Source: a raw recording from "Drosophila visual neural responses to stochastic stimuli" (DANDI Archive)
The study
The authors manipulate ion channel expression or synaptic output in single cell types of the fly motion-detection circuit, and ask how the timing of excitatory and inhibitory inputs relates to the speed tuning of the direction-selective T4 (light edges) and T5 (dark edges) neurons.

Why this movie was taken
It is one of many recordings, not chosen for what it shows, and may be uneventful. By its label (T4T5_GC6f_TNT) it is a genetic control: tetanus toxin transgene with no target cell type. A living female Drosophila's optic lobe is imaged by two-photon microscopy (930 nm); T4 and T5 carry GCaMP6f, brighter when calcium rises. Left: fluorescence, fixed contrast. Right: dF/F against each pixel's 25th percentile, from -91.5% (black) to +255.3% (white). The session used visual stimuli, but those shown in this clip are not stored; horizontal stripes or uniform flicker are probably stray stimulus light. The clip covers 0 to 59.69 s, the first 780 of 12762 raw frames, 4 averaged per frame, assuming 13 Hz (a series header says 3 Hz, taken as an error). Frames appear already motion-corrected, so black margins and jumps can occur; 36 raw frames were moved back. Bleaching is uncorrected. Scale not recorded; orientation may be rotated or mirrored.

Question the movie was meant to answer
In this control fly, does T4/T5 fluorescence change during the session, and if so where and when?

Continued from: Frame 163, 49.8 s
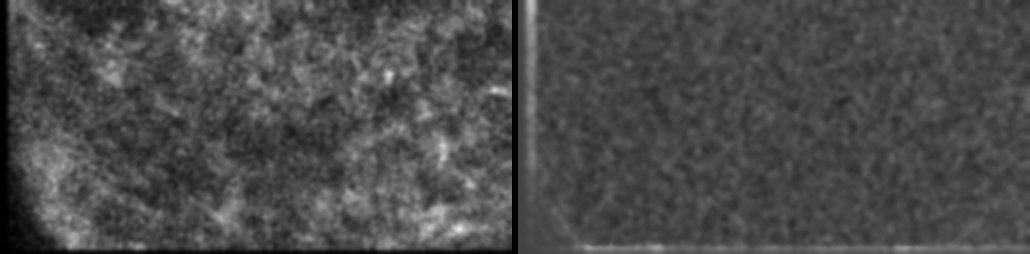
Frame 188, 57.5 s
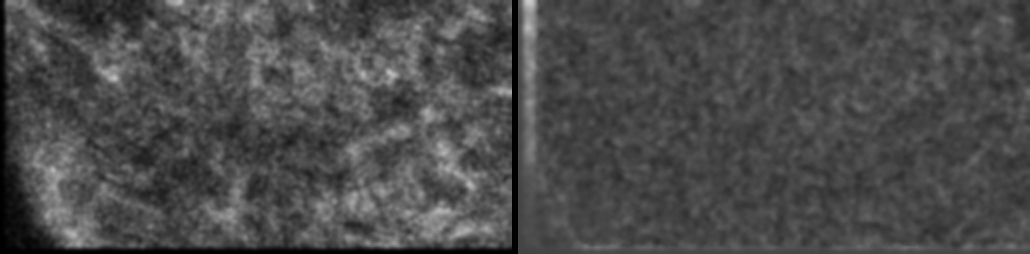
T4/T5 neurons stay at rest through this interval, with no arbor holding a calcium rise. The left-side arbor that was strongly loaded at 47.4 s remains flat in dF/F, so its drive has not returned. Clumps and branches still visible in raw fluorescence therefore mostly show baseline indicator. Median dF/F is only about 1 to 3%, so the whole neuropil is near its quietest.

At 55.1 s a few short, elongated spots on the upper right side of the neuropil rise weakly in dF/F and are gone by 55.4 s. They appear with fine streaks across much of the tissue and a change at the lower registration edge, so displacement is likelier than calcium entry, although a weak bouton response could be hidden there.

Successive sweeps have begun 10 to 13 s apart, which would put the next bout near 56 to 59 s. At 57.5 s the processes are still near rest, with only a faint oblique line on the right, so the recurrence is neither confirmed nor excluded.

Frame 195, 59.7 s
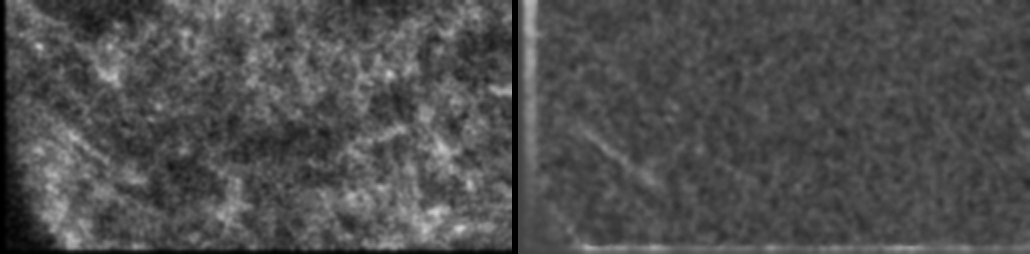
A T4/T5 neurite on the left side of the neuropil probably starts to take in calcium as the clip ends, while the rest of the population stays near rest. The tissue is flat in dF/F through 58.5 s. By 59.1 s this neurite rises weakly along a thin line, with a fainter parallel one toward the upper left. By 59.7 s the signal reaches farther inward to a slightly broadened tip, but no arbor fills as in the earlier sweeps. It is the same neurite that rose at 9.8 s, before the first sweep, and at 34.2 s, during the third, so its activity recurs about every 24.5 s. Weak depolarisation at the start of another bout would explain that.

Tissue movement remains possible, because the lower registration edge brightens just before and alongside the neurite. Over the clip, however, the neurite does not follow that edge, and large frame jumps in quiet periods leave it dark, which favours calcium. Activity in other flies from the dataset also begins to rise at 57 to 59 s. The clip stops before an arbor could settle it, so a fifth bout is likely but unconfirmed.

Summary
T4 and T5 combine excitatory and inhibitory inputs from neighbouring points in visual space with different delays. Preferred motion depolarises them, calcium channels open, and GCaMP6f brightens. In this control the input synapses should work normally. The clip opens with a rise across much of the neuropil, strongest in puncta at 0.3 s and in paired clumps at 0.6 to 0.9 s, that clears by about 4 s. The population then mostly rests, apart from four sweeps of two to three seconds. From 11.1 to 13.8 s excitation passes through successive arbors from the upper left to the lower edge and along a diagonal strip to the right. A weaker pass at 23.4 to 25.2 s repeats part of that route. The next two run the other way: from a right-hand branch to the lower and upper left at 33.5 to 35.4 s, and again, starting weakly, at 46.2 to 48.3 s. Most sites clear within about a second. Edges crossing successive receptive fields, first one way and then the other, would explain this, though the stimulus is not stored. A left-hand neurite rising at 59.1 to 59.7 s probably carries calcium, and may open a fifth bout.

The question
Yes: fluorescence changes. Median dF/F rises to about 44% at 0.3 s, and later changes are brief and confined to small groups of processes while most of the neuropil stays near baseline, as at 22.5 s. The strongest are along the lower edge at 12.0 to 13.2 s and in the right-hand branch at 33.8 to 34.2 s, with others at 11.4, 23.4 to 24.9, 34.8, 47.4 and 48.0 s. Saturated arbors stand beside flat tissue at 12.6 and 33.8 s, which displacement poorly explains. Spontaneous activity is also a poor explanation. Another control fly has the same four bouts at the same session times and in the same two directions, and activity in most of the other flies compared rises and falls on a similar schedule. The visual protocol is therefore the likely drive. The clip covers only 780 of 12762 raw frames, and layers and cell type are unresolved. It cannot show which stimulus was used, speed tuning or the effect of the transgene.

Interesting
1. The four sweeps began at 11.1, 23.4, 33.5 and 46.2 s, and one neurite rose at 9.8, 34.2 and 59.1 s. Repeated stimulus epochs shared between flies would explain this better than an internal rhythm. Confidence in stimulus locking is fairly high, in the kind of stimulus low. Align the full recording to the stimulus log, and record in darkness. Confirm the frame rate too, since 3 Hz would stretch every interval about fourfold.

2. Two sweeps ran from upper left to right and two from right to left, over much the same arc but through partly different processes. Opposed edges could recruit T4/T5 subtypes with opposite preferences, and the two passes each way could be a light and a dark edge. Confidence in the reversal is high, in subtype or edge polarity low. Present light and dark edges in known directions, map receptive fields, and image T4 and T5 separately with a layer marker.

3. The opening response took seconds to clear, in the paired clumps and across the neuropil, while the right-hand core went from saturation to its surroundings in under a second. Sustained input, slower calcium extrusion, or early bleaching could explain this. Confidence is low, with one slow example and some depth movement. Compare decays after matched brief stimuli, using a calcium-insensitive second fluorophore to correct for movement and bleaching.

